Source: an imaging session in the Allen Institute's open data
# A visual cortex that keeps hold of a standing image

This mouse would not run. The experiment linked a pattern of vertical stripes to its wheel, so that running would move the stripes and the link could then be broken. Instead the animal sat for 26 minutes in front of a picture that hardly moved.

Visual neurons are known for responding to change, and images held still on the human retina tend to fade from view. Yet here more than a third of the recorded neurons reported where the stripes lay on the retina, through still periods of up to three minutes. Together they gave that position to better than one degree. The signal survived stillness much better than it survived a disturbance. When the picture was interrupted for a third of a second, the cortex burst, then rang while its activity sank, and it needed about three seconds to restore its report of an image that had long since returned.

## The circuit and the experiment

Primary visual cortex (V1) receives the eye's signals through the thalamus, chiefly in layer 4. It passes them to its upper layers, to the output cells of layer 5, and to neighbouring areas such as the lateromedial area (LM). One theory holds that this circuit also compares what it sees with what the animal's movements predict. In running mice, a sudden halt of visual flow does excite upper-layer neurons (Keller and colleagues, 2012), although ordinary visual selectivity may explain such responses (Muzzu and Saleem, 2021).

The mouse was a four-month-old male with the calcium indicator jGCaMP8s targeted to neuronal cell bodies, excitatory and inhibitory alike. In all, 1,051 cells in V1 and 747 in LM were followed for 72 minutes, at four depths per area from 60 to 387 µm. Activity is given as ΔF/F, the percentage rise of fluorescence above a cell's baseline.

The wheel-linked stripes formed a grating that repeated every 25°. It was interrupted for 0.35 s by a halt, a grey blank, or a drifting grating rotated by 45° or 90°, 35 times each. Series of briefly flashed, drifting gratings came before and after. Later came a replay of prerecorded stripe motion with the same interruptions (eight of each), a noise movie, and small patches for mapping receptive fields. The wheel moved for about 5% of the session, in back-and-forth fidgets.

The cortex was in working order. Selective responses began within about 90 ms of a grating appearing. Of all cells, 69% distinguished between grating directions, 26% had a clear receptive field, and 93% responded repeatably to the movie.

## A standing image is held for minutes

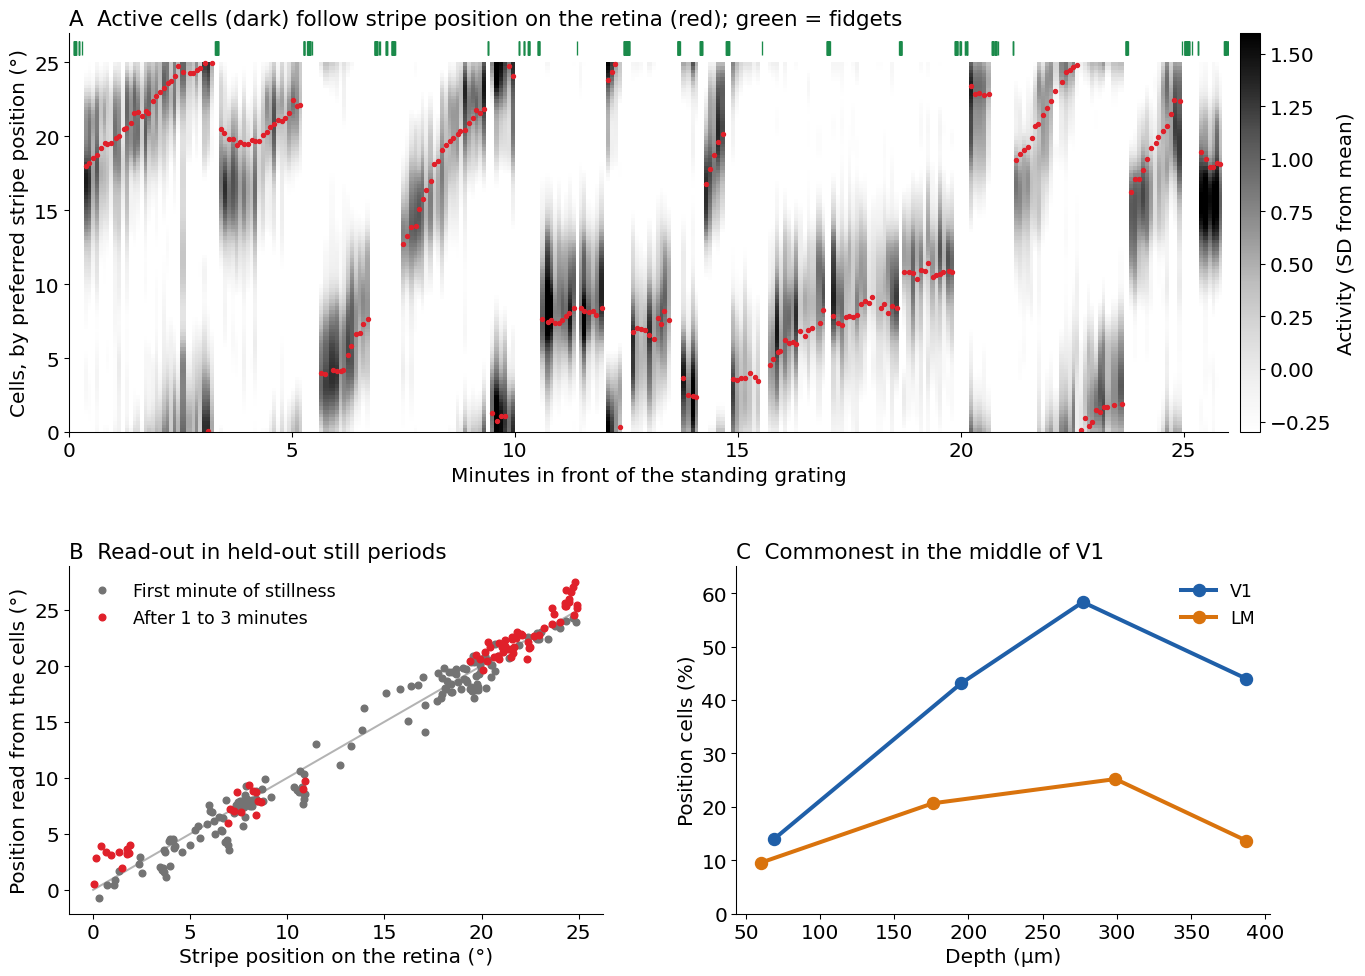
**1. Cells report where the stripes fall on the retina.** Fidgets shifted both the grating and the eyes. Between them lay 19 still periods, lasting 22 to 175 s and mostly punctuated by the interruptions. In each, a particular set of cells was active, and after a fidget a different set usually took over (panel A). When the stripes later landed on the same part of the retina, the earlier set came back.

In 661 cells, 37% of the total, retinal stripe position predicted more than a tenth of the slow variation in activity during still periods that had not been used to find the cell's preference. I will call these position cells. With positions shuffled between periods, typically fewer than 1% qualified, and never more than 6%. The cells cared about screen and gaze combined, with the scale of the eye's movements estimated from the cells themselves. Screen position alone accounted for 10% of cells, and gaze, pupil size or elapsed time alone for about 3% each. The two largest slow patterns in the whole population were both mainly stripe position. Without knowing where the eye pointed, one could easily have mistaken them for spontaneous activity.

Position cells made up 49% of V1 cells and 20% of LM cells, a gap that remained among cells recorded with similar noise. They peaked at 58% in V1 at 277 µm, a level of small, tightly packed cells that is probably layer 4. Only 10–14% of the most superficial cells qualified (panel C). Close neighbours shared a preferred position hardly more than distant cells did, so a common background glow cannot explain the result.

The likely mechanism is the classical simple-cell receptive field, whose separate bright and dark zones fit a grating at only one position. Cells that pool many such inputs lose that fussiness, which would explain the decline from the middle of V1 to its top and to LM.

**2. The report barely fades.** Five seconds of population activity located the stripes with a median error of 0.8°, where guessing gives about 6° (panel B). The error was 0.9° in the first 15 s of a still period and 0.9° after more than a minute. Over that time the position signal lost only about a tenth of its strength. It did not need the interruptions to refresh it: more than 30 s after the last interruption or fidget, the error was 0.7°, and the signal lasted through the longest unbroken stretch, about 100 s.

The image was not perfectly stable. It crept over the retina at a median 0.04° per second, mostly because the eye drifted, and activity passed smoothly from cell to cell in step with it. The position read from the cells followed this creep with a correlation of 0.92. The thalamus probably supplies a sustained input that adaptation never fully removes. The creep may help to keep that input alive: in three of the four longest periods it added up to 7–9°, about a third of a stripe cycle.

## What an interruption does

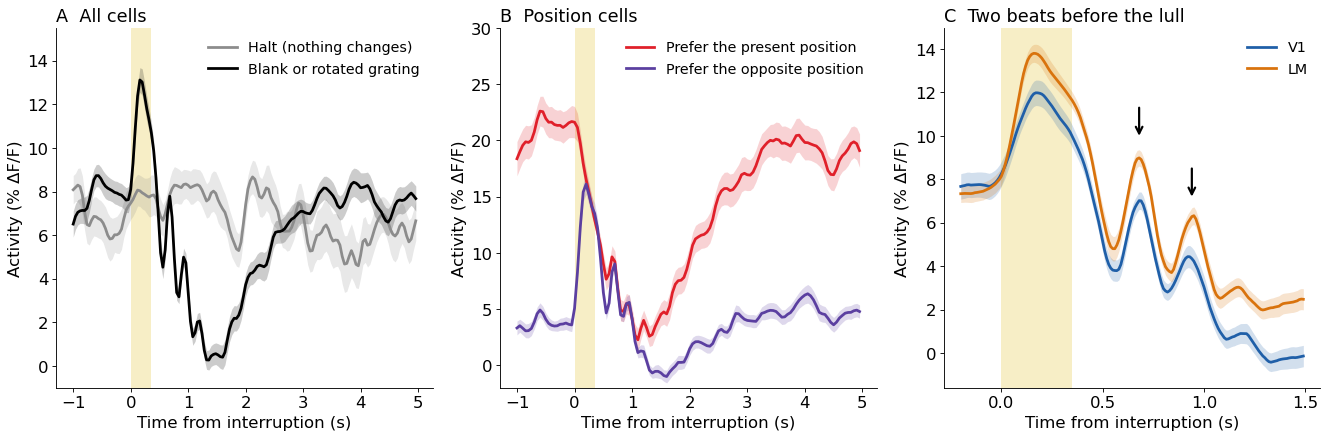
**3. Cells respond to the new picture, and a halt is no event at all.** Halting an already motionless grating changed nothing on the screen, and no cell responded significantly (panel A; yellow marks the interruption, and bands show standard errors). This session therefore cannot test whether cortex signals a mismatch between running and seeing.

Each rotated grating excited 19% of cells, and the blank excited 12%. The rotated gratings recruited largely the cells that responded to the same gratings in the flashed series, with correlations across cells of 0.72 and 0.75. Cells tuned to the two rotated gratings reached 51% and 45% ΔF/F, against 41% and 33% in the flashed series. But they reached 58% and 55% when the same gratings interrupted the replay, where the wheel controlled nothing. The extra response needs no link to movement. It may arise because these cells had been resting while only vertical stripes were on view, although a purely visual surprise signal would look the same.

Position cells that had been quiet jumped into activity while the active ones fell (panel B). That suggests a negative afterimage, but the evidence is mixed. A true afterimage should favour cells preferring the exactly opposite stripe position over cells preferring an intermediate one. It did so during the horizontal grating, on 21 of 22 occasions. During the plain blank, both groups reached the same 12% ΔF/F, though the opposite cells had started lower.

**4. The cortex then goes quiet, although the stripes are back.** Between 1.1 and 1.9 s after a visible interruption began, mean activity stood at 1.3% ΔF/F, down from 7.6%. It fell after 50 of the 52 interruptions that were well clear of fidgets and of each other. Distinct calcium transients halved, from 3.7 to 1.8 per cell per minute. In total 68% of cells were suppressed and 2% excited, and suppression reached 84% of cells in the middle of V1. The lull was deepest at about 1.5 s, half over by 2.4 s and nearly gone by 3 s. It was as deep at the end of the 26 minutes as at the start.

The lull weakened the position signal without erasing it. Cells matching the current stripe position normally exceeded oppositely tuned cells by 17 percentage points. The gap shrank to 5 during the lull and was back to 14 by four seconds. The error in reading out position went from 0.8° to 3.1° and back to 1.1°. With the surrounding tissue's fluorescence subtracted in full, the error rose only to 1.4°, and 42% of cells remained suppressed.

Exhaustion from the burst does not explain the lull. Cells that the interruption failed to excite fell further than the rest, and bigger bursts did not bring deeper lulls. Nor was the mouse startled: it did not blink, its pupil width changed by less than 1% on average, and it fidgeted no more than usual.

The lull mainly removed sustained activity. Eight 45° gratings that arrived within 2.5 s of an earlier interruption still drove responsive cells to 25% ΔF/F, against the usual 29%. During the moving replay, where ongoing activity was already lower, the dip was only from 5.5% to 4.2%. My guess is that any abrupt full-screen change recruits slow inhibition in cortex or thalamus. A fresh image could break through it, while the weak drive from a long-adapted image could not.

**5. As activity falls, both areas ring at about 4 Hz.** Activity rebounded at 0.68 s and again at 0.94 s, that is, 0.33 and 0.59 s after the standing grating returned (panel C). The beats came together in V1 and LM and kept their timing in both halves of the 26 minutes. The first was present after 57 of 65 interruptions and the second after 47, where chance would give half. The first beat involved 41% of cells, or 12% with the surrounding fluorescence subtracted in full, so much of it is a weak, widely shared signal.

Later beats varied in timing and so vanish from the average, but after single interruptions the rhythm often ran on through the lull. Between 1.2 and 2.2 s its amplitude at middle depths was still 1.3 times the usual level in V1 and 1.7 times in LM.

Electrical recordings have shown that visual stimuli can set off 3–5 Hz oscillations that reduce the responsiveness of mouse V1 (Einstein and colleagues, 2017). Familiar stimuli evoke a similar rhythm (Gao, Lim and Chubykin, 2021). The beats here are probably the same phenomenon, with inhibition and rebound alternating, perhaps in the loop between thalamus and cortex. Ringing and lull may be two sides of one inhibited state.

## Grey screens and a lost bias

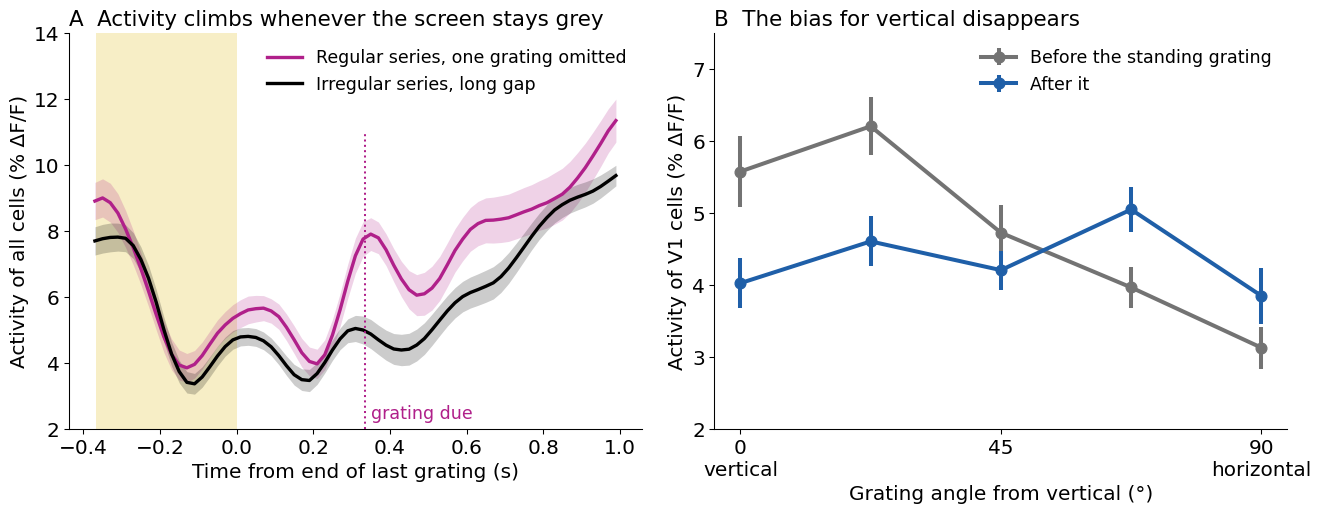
**6. Many cells become active when a grating goes away.** A flashed full-screen grating excited its own tuned minority and lowered the activity of the population as a whole (panel A; yellow marks the grating). Late in long grey gaps between flashed vertical gratings, 47% of cells were more active than during the flashes, and only 9% were less active. Cells produced 5.6 transients per minute in these gaps, about as many as during the movie and nearly twice the 3.0 seen during the moving stripes. A cell's activity on grey said nothing about its activity under moving stripes (rank correlation −0.03).

These rates rest on only 26 s of gaps and may reflect a passing rebound. During receptive-field mapping the screen stayed grey for minutes apart from one small patch, and with the patch away from the cells' fields, transients were only about half as frequent as in the gaps.

This matters for interpreting responses to missing stimuli. When one flash was left out of a regular series, 47% of cells were more active than during a grating, which looks like a widespread surprise signal. But activity climbed just as much during long gaps in an irregular series, where no flash was due at a fixed time. Over the first second the rise was 5.0 percentage points for omissions and 4.8 for gaps, and it involved similar cells (correlation 0.5). Rebound from suppression is the simpler explanation.

One detail leaves room for expectation. A bump at the moment the next grating was due was larger in the regular series, 7.9% against 4.9% ΔF/F. However, it came about 0.33 s after the last screen change, exactly like the first beat of the ringing, and the two series used different mixes of orientations. It may simply be another such beat.

**7. After the long stare, the population no longer favours vertical.** Before the standing grating, mean ΔF/F in V1 was 1.62 times as high during near-vertical flashes as during near-horizontal ones (95% interval 1.40–1.90). Afterwards the ratio was 0.93 (0.80–1.09; panel B). In LM it fell from 1.37 to 1.07. Much of the bias was a widely shared signal: with the surrounding fluorescence subtracted in full, V1's ratio went from 1.23 to 1.00. The bias did not return in the six minutes of the later series, or in a faster series that ended 11 minutes after the stare.

Adaptation to the vertical stripes is the obvious candidate, but simple tiring of the vertical-tuned cells fits poorly. Cells preferring near-vertical gratings lost only 6% of their best response, and those preferring exactly vertical lost nothing. Cells preferring near-horizontal gratings gained 19%. The change may lie in the weak, broadly shared drive and inhibition that each orientation supplies to the whole network. Nor need the stare be the cause. V1's bias had already shrunk by about 40% between the first and last two minutes of the earlier series, so it might have faded anyway.

## Fidgets divide the cortex by depth

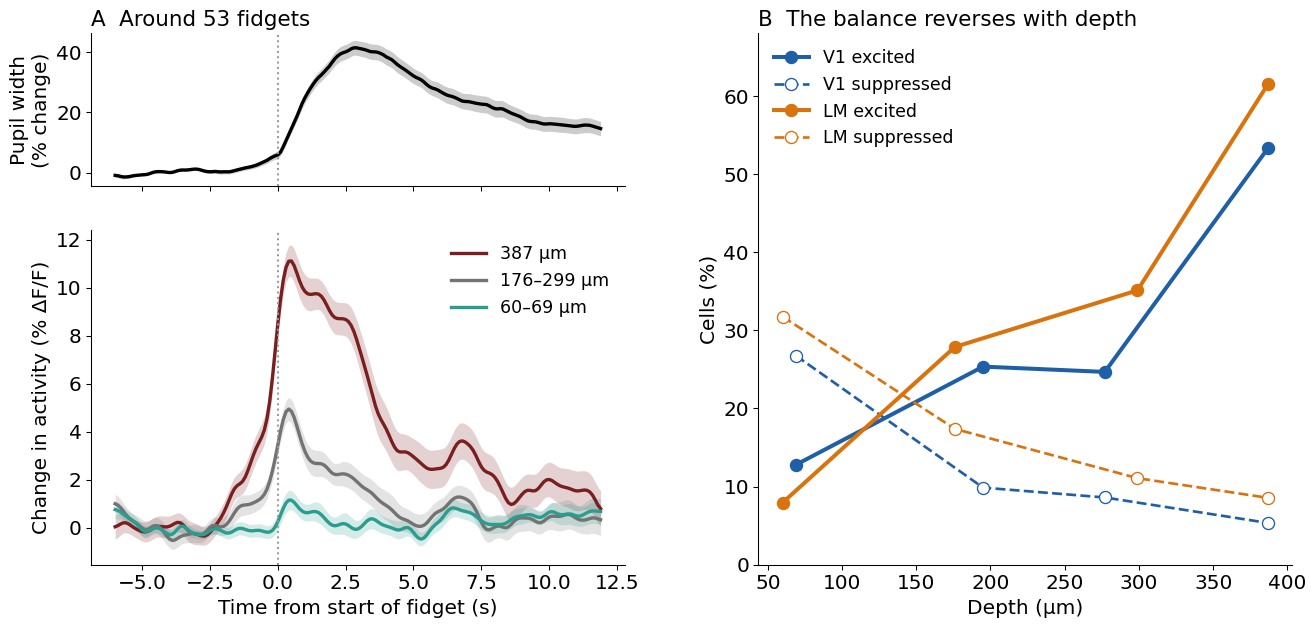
**8. Movement and arousal excite the deep cells and few of the most superficial.** The mouse made 53 bouts of fidgeting, typically 6 s long, in which its pupil widened by a median 49% at the peak. Its rapid eye movements belonged to these moments too: 88% of 172 came within a second of wheel movement, where chance would give 14%.

At 387 µm, probably upper layer 5, fidgets excited 58% of cells and suppressed 7%. At 60–69 µm they excited 11% and suppressed 29%, with little change in the mean. Subtracting the surrounding fluorescence in full hardly changed the deep figures but left the superficial ones nearly balanced, at 13% and 18%. V1 and LM showed nearly the same gradient (panel B), in contrast to their very different shares of position cells. Deep cells rose more than superficial ones in 50 of the 53 bouts.

Wheel-driven motion of the stripes was not needed, because deep cells also responded when the wheel was disconnected from the screen, although eye movements still shifted the image. Movement of the brain is unlikely to be the main cause. Distinct calcium transients in deep cells doubled, and the gradient persisted in quiet periods at least 10 s from any wheel movement. There, deep activity rose with pupil size (correlations 0.24 in V1 and 0.36 in LM) and superficial activity fell (−0.30 and −0.23).

Acetylcholine is a plausible messenger. Its axons in visual cortex signal locomotion, and stimulating them enhances responses in layer 5 but not in layer 2/3 (Yogesh and Keller, 2024). It was not measured here.

## What this adds up to

In this one quiet mouse, the middle of V1 carried a precise and lasting record of the retinal image. Fewer LM cells carried it, though enough to locate the stripes to 0.9°, and the deep cells of both areas also reflected the animal's own state. Abrupt changes on the screen excited a tuned minority and then suppressed much of the population. Where responses resembled surprise, stimulus tuning and rebound from suppression could account for most of what was seen.

The recording does not separate excitatory from inhibitory cells, so the role given to inhibition is an inference. It also cannot say what the mouse perceived. If perception follows these neurons, a mouse should see a standing pattern well after minutes of stillness, and worst about a second after that pattern blinks.

